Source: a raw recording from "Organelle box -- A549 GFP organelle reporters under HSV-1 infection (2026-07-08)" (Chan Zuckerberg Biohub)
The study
Live A549 human lung adenocarcinoma cells, each well carrying one GFP-tagged organelle marker, were left uninfected or infected with mCherry-tagged herpes simplex virus 1 at MOI 3, and imaged every 3 h on a spinning-disk confocal. The collection allows organelles, nuclei and cell shape to be compared with and without infection.

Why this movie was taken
It is one field of an uninfected control well (A4), one of 18 control fields with this marker (wells A4, D4), beside 32 infected fields (B4, C4). Nobody chose it for what it shows. Top left: GFP-PEX3, marking peroxisomes (maximum projection, perhaps not the cells' whole depth). Top right: label-free phase reconstructed from brightfield, one plane. Bottom left: the virus's mCherry channel, one plane; no virus was added here. Bottom right: Hoechst (DNA), one plane. Seven frames, at 0, 3, 6, 9, 12, 15 and 18 h after virus was added to the infected wells; 0.351 µm per pixel. Cells can move, divide or detach unseen between frames. Fluorescence has gamma 0.7 and fixed contrast, and bright parts can saturate. Bleaching, drift and focus are uncorrected.

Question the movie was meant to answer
Without virus, do peroxisome signal and distribution, cell shape, cell number and nuclei change over 18 h, and if so how?

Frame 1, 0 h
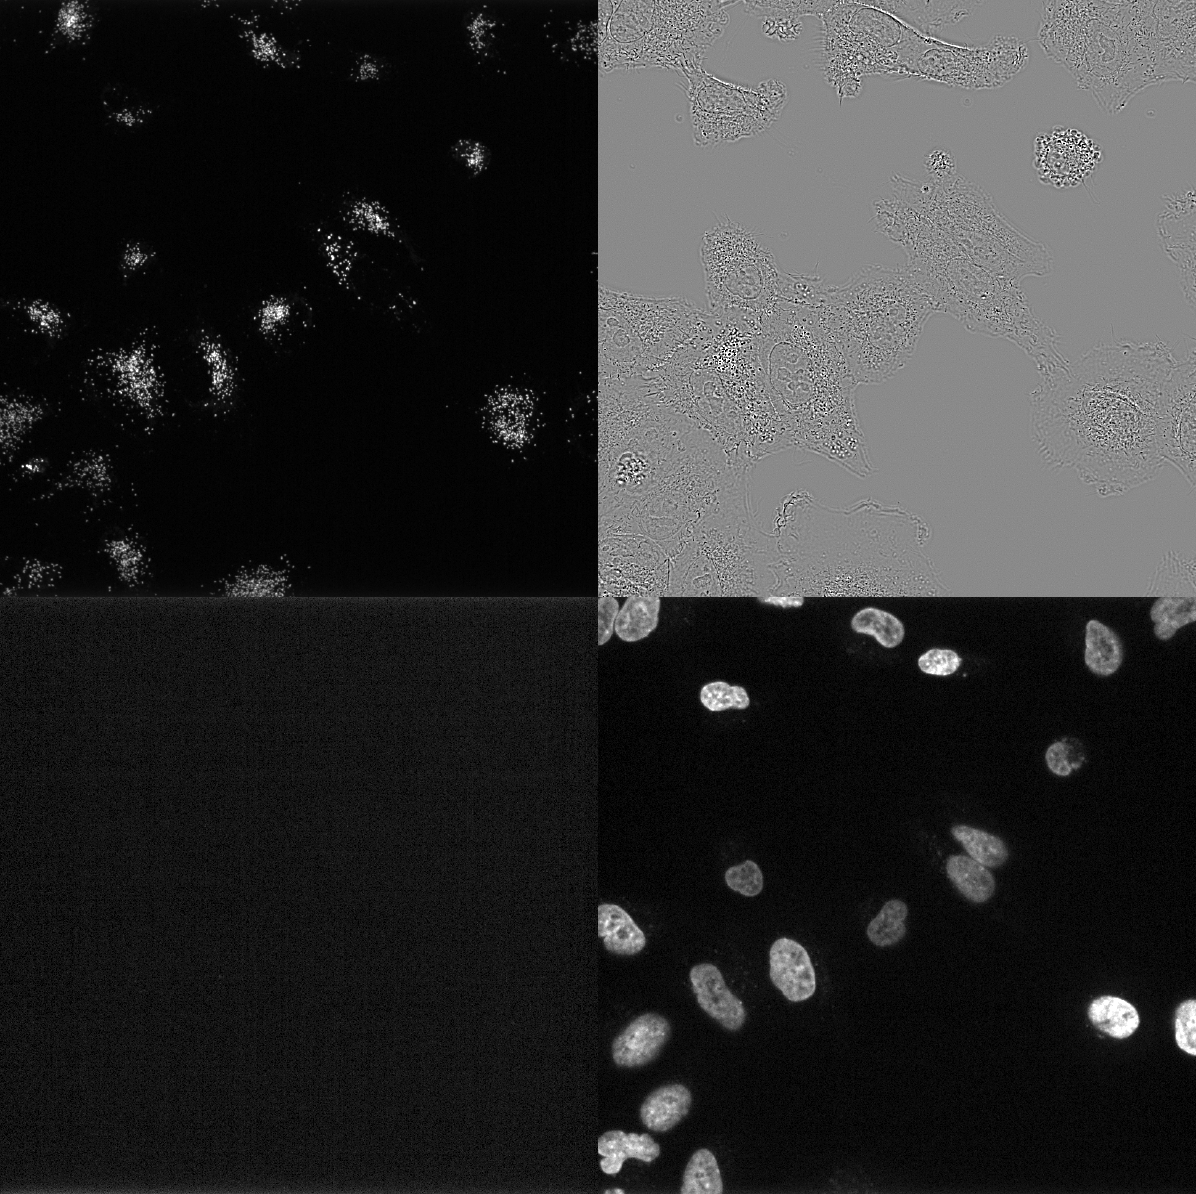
These A549 cells are epithelial-like lung carcinoma cells that crawl, spread and divide on the dish, and here they form loose groups with roughly a third of the field still open to grow into. PEX3 is a peroxisomal membrane protein that helps bring in other membrane proteins, so GFP-PEX3 outlines organelles that oxidise very-long-chain fatty acids, break down hydrogen peroxide and support antiviral signalling. Peroxisomes multiply by growth and fission, ride microtubules and are removed by pexophagy. This well tests how much all of this drifts without virus.

At the start, most cells are flat and attached, with thin ruffled margins and smooth interphase nuclei; I see no clear mitotic figure. Their peroxisomes are separate puncta, densest beside the nucleus and sparser outward, probably reflecting microtubule organisation and the thicker cell centre. Peroxisome number and signal differ between cells, perhaps through unequal GFP-PEX3 expression. Two abutting nuclei share what may be one binucleate cell or two overlapping cells, with unusually coarse puncta beside the lower one.

One isolated cell, about 20 µm across, is round and granular. Its nucleus is notched where a compact peroxisome cluster sits, but its DNA is neither condensed nor in fragments, so poor attachment fits at least as well as dying. The mCherry channel holds only background, as expected without virus.

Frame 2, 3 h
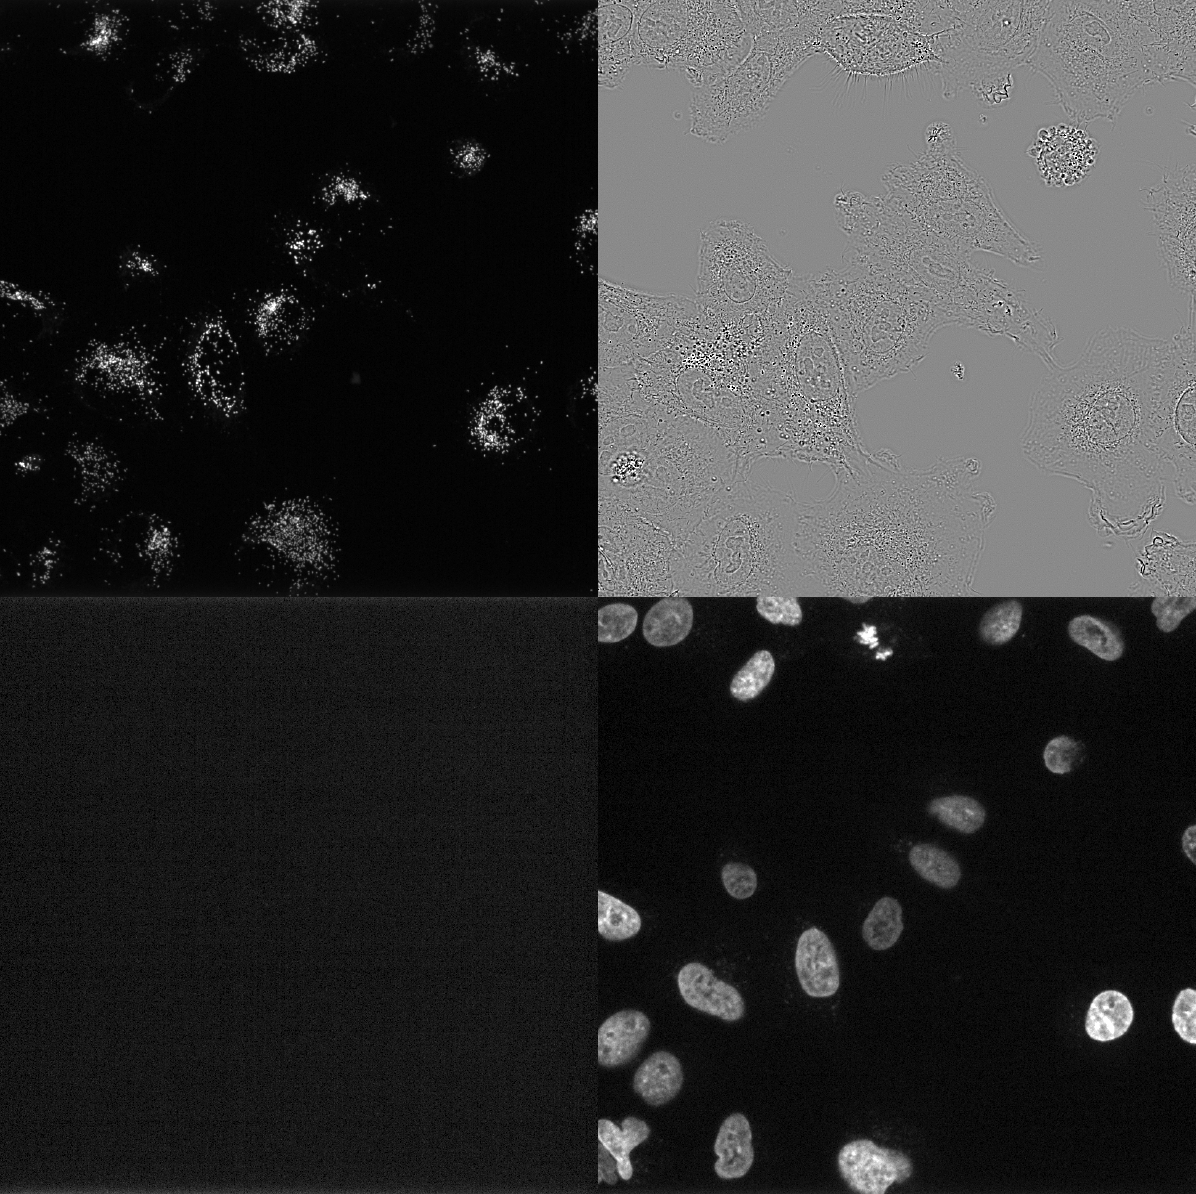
One cell at the top has entered mitosis, so this uninfected culture is cycling. Its DNA has condensed into bright, ragged chromosome masses, and retraction fibres along its lower edge show its margin has pulled in. The smaller separate clump could be chromosomes not yet aligned, as in prometaphase, but one optical plane cannot exclude a tilted plate. Its peroxisomes surround the chromosomes and leave the centre clear, probably because the spindle excludes them; in other cells this spread helps both daughters inherit some.

Neighbouring cells crawl and remodel. The two abutting nuclei have separated, each with its own peroxisome cluster and cell body, so two overlapping cells now seem likelier than one binucleate cell. Elsewhere, one central cell's peroxisomes shift from a one-sided crescent to a ring around the nucleus, so perinuclear clustering changes without virus, probably through microtubule transport and cell reshaping. The round granular cell stays put, and mCherry remains at background.

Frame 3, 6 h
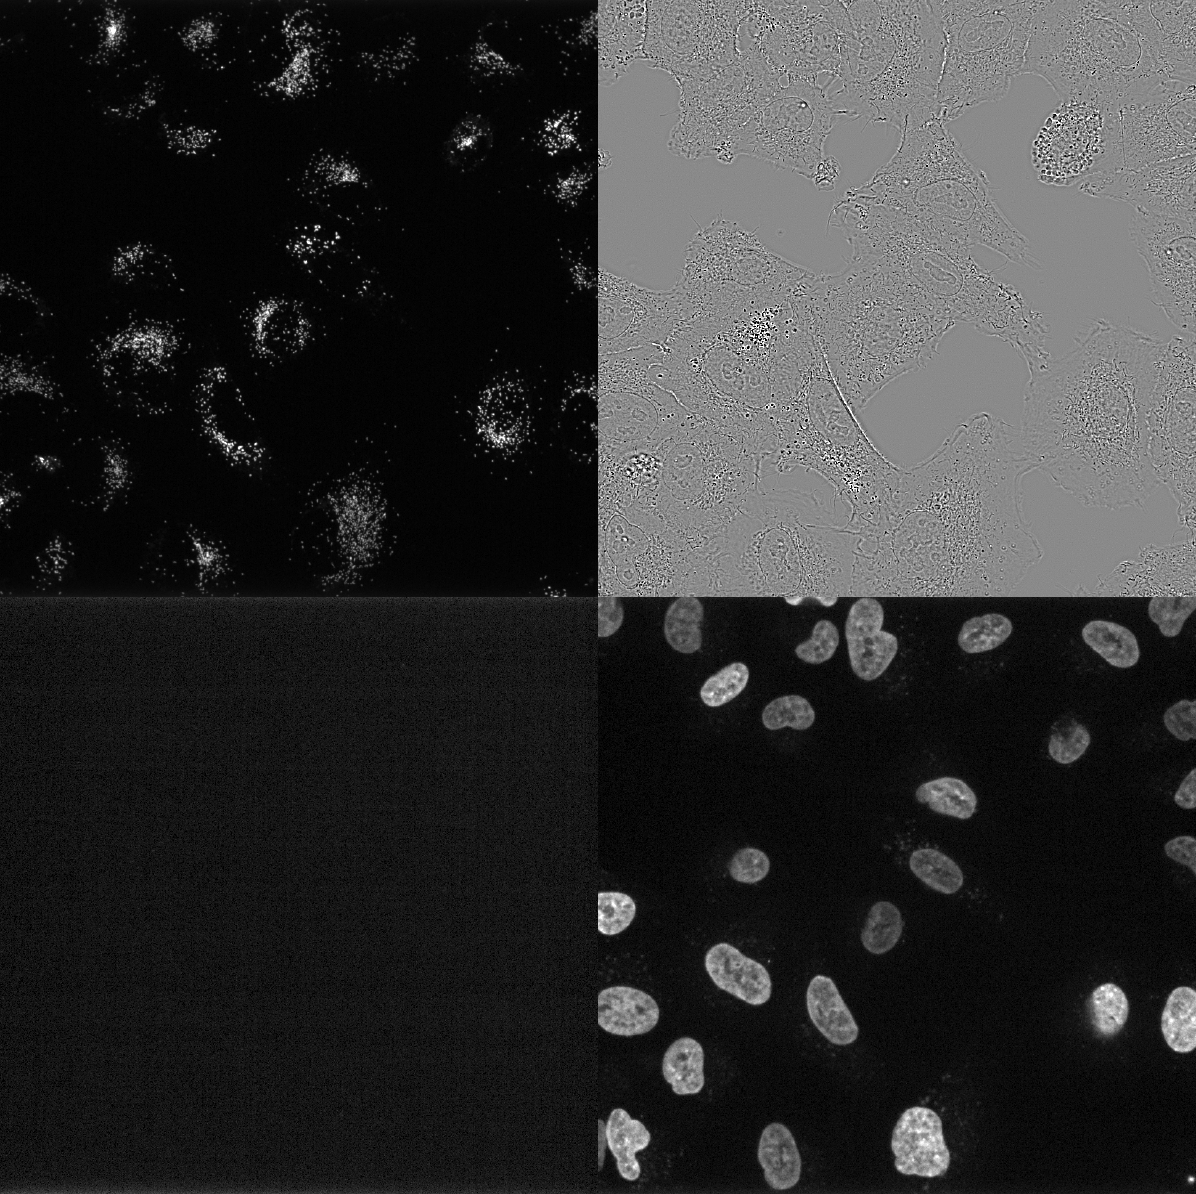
The mitotic cell has probably divided. Its condensed chromosomes are gone, and two small, similar, indented interphase nuclei now lie nearby, each with a modest and nearly equal peroxisome signal, as expected if the mother's organelles were shared evenly. The movie missed the split, however, and a large lobed nucleus now occupies the mitotic site. It most likely belongs to a neighbour that crawled in from the edge, where a sliver of nucleus and a dense peroxisome patch already lay at 3 h; its peroxisome signal is more than twice what the mitotic cell held, so a failed division fits poorly.

Crawling cells are also filling open space, and others appear at the field's edge. The large cell at the bottom advances, its nucleus moving almost 20 µm, with most of its peroxisomes ahead of its nucleus, probably following its microtubules. A neighbour with a taut, straight border has exchanged its peroxisome ring for a one-sided crescent, further evidence that this layout changes without virus.

The granular cell has elongated and reached its neighbours, so it is alive and beginning to spread. mCherry stays at background.

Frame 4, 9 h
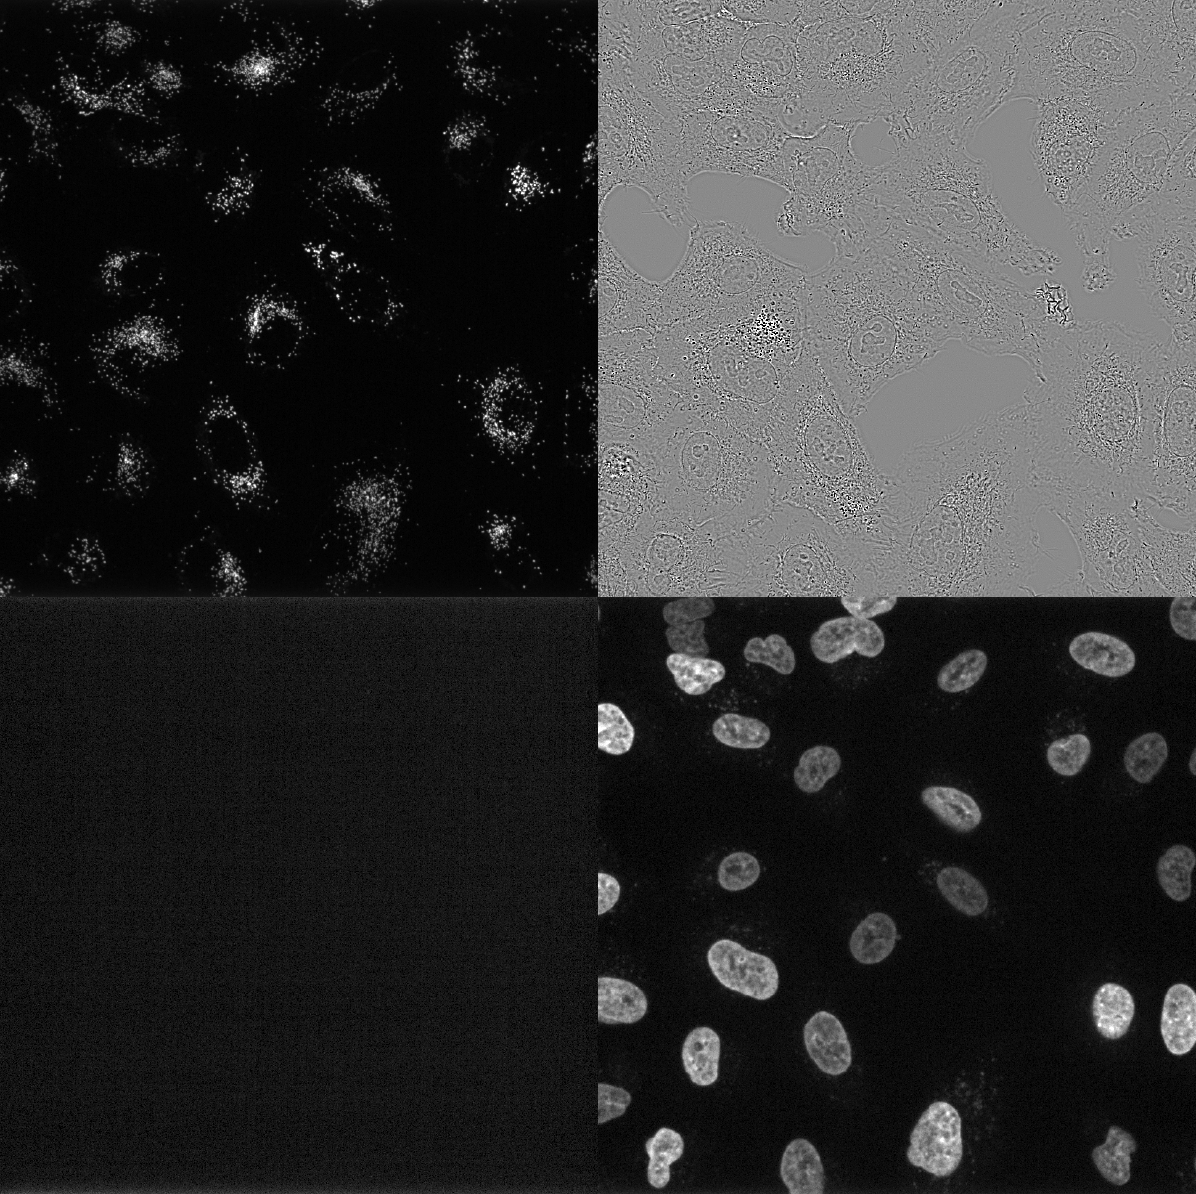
The cells keep crawling and spreading, joining the loose groups into a more continuous sheet. Those in the upper left advance across the open space, reducing it to small pockets, while new nuclei appear at the left and lower-right edges. Open area falls from about 16% of the field to about 6%, and any rise in cell number here partly reflects migration.

The cell with the taut border has relaxed. Its straight edge has softened and its nucleus is again a smooth oval. Its peroxisomes have not returned to a ring: more than half now gather at one end of the nucleus, with a smaller tuft at the other. The layout thus keeps changing as the cell changes shape, probably because tension and shape reposition the microtubules that carry the organelles.

The granular cell has flattened, with a clear, smooth nucleus and discrete peroxisomes, so it was living and poorly spread, not dying. The likely daughters are still similar in size, each with its own peroxisomes, and have moved apart to about 43 µm, supporting completed division. The nearby nucleus stays lobed, with peroxisomes gathered by its cleft, perhaps near the centrosome. I see no new mitosis, and mCherry stays at background.

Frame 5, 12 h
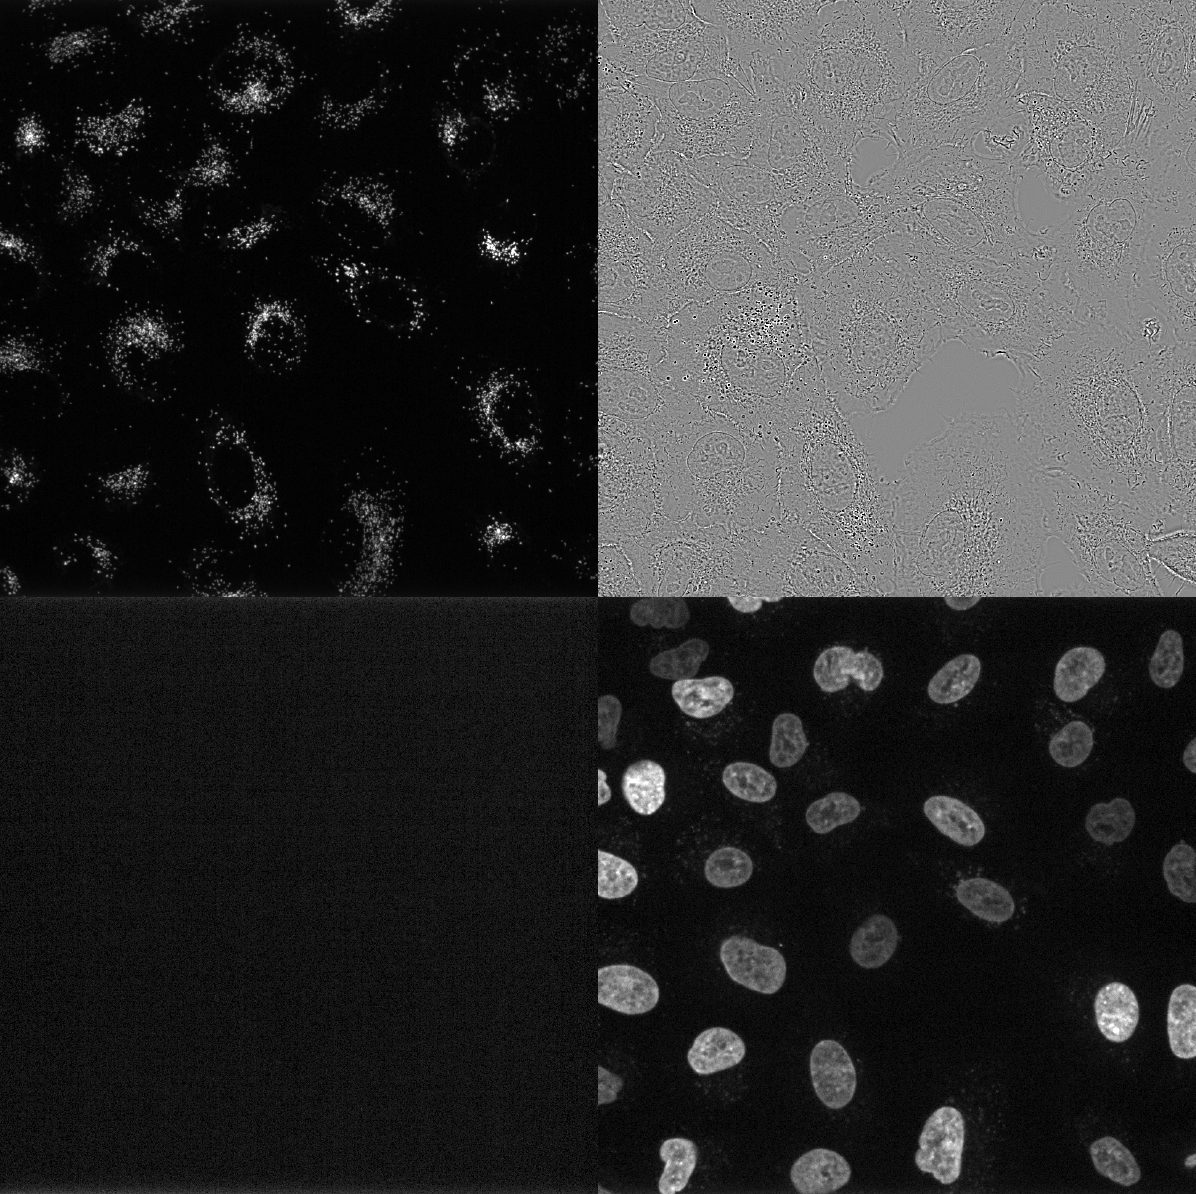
The cells are closing most of the remaining gaps by crawling and spreading, leaving only about 2% of the field clearly open. The upper-left gaps have closed, with one small pocket left near the lobed nucleus, and the right-hand channel is largely filled. One cell with coarse peroxisomes moved roughly 26 µm into that channel, its organelles on the leading side of its nucleus. The large bottom cell extends a broad, thin front into the last big gap, but its nucleus barely moves and its densest peroxisomes now lie beside the nucleus rather than ahead. Peroxisomes thus need not follow an advancing edge, probably because microtubules hold many near the cell centre.

I count about 36 nuclei, against 32 at 9 h, including those cut by the edge. I see no mitosis, so migration probably explains much of the rise, though a missed division is possible. The lobed nucleus is more deeply cleft, with peroxisomes still by the cleft; a stable misshapen nucleus now seems likelier than brief squeezing. Peroxisomes remain punctate with no clear overall change in signal, and mCherry stays at background.

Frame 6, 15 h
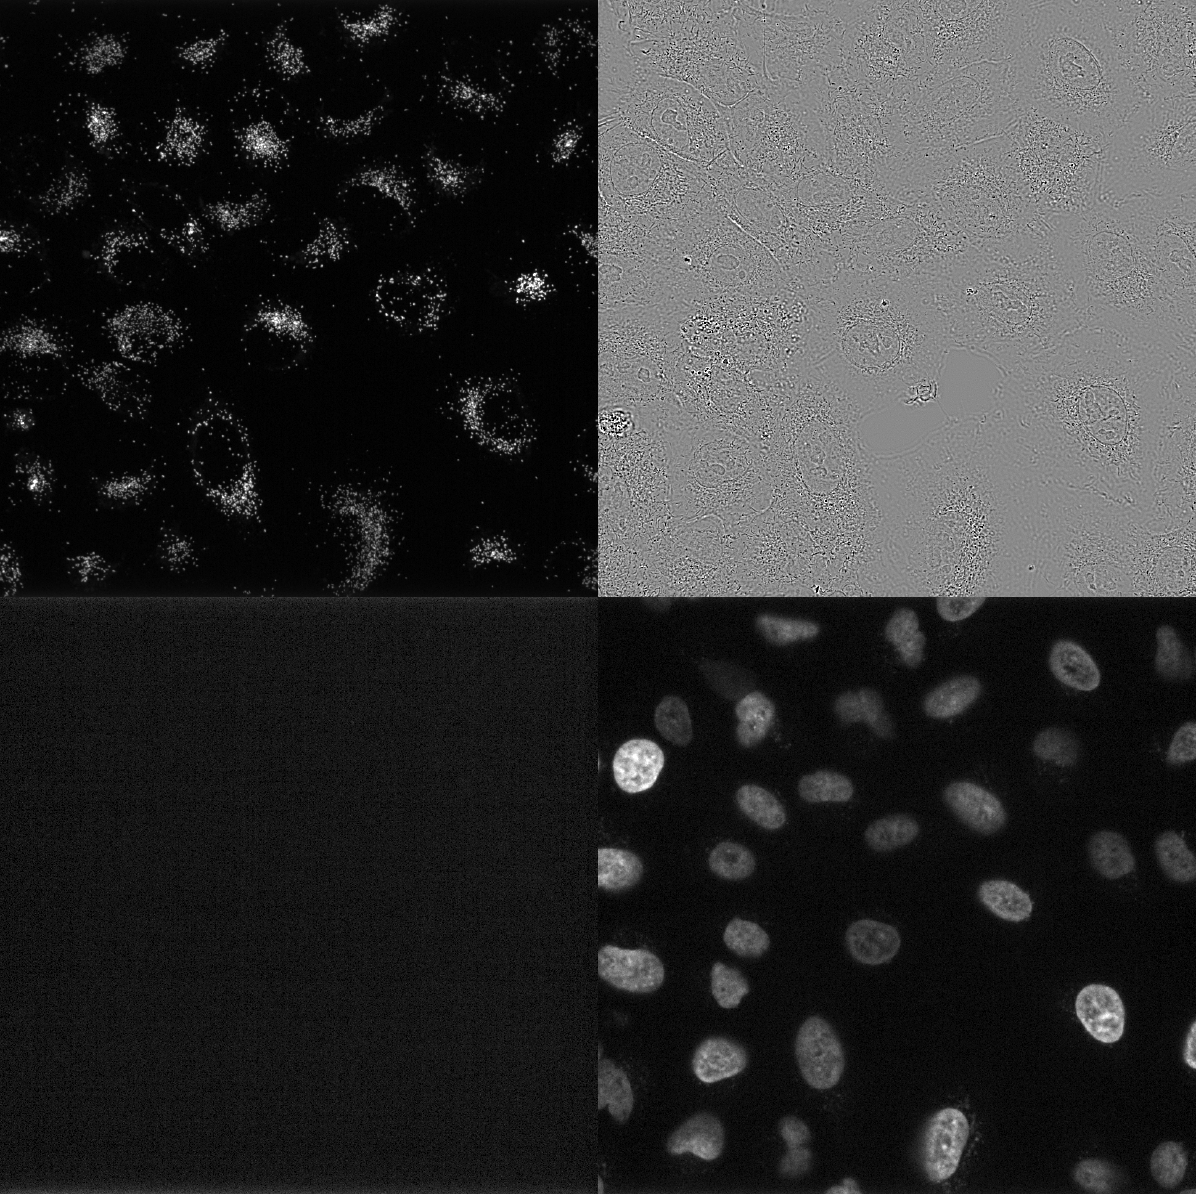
Probably two more cells have divided unseen. The large indented nucleus in the vacuolated cell, left of centre, is gone, and two nuclei of about half its area lie close together in its place. Peroxisomes flank both, but the upper one holds roughly three times the signal, so the organelles were shared unequally. The deeply cleft nucleus near the top has probably divided too: one irregular nucleus, about a third smaller, lies beneath its site and a second of similar size above it, each with a peroxisome cluster, again unequal. The second could still be an arrival.

Spreading cells have closed the small upper pockets and narrowed the last big gap. I count about 38 nuclei, barely more than at 12 h despite two probable births, so exits probably offset arrivals. The central cell draws its peroxisomes, already mostly on one side, into a tighter cap. At the left edge lies a granular body about 10 µm across, with peroxisomes but little in-plane DNA. A similar body lay nearby until 9 h and was not visible at 12 h, so it is probably the same one carried back into view rather than a newly rounded cell. Many nuclei look softer, probably from focus. mCherry stays at background.

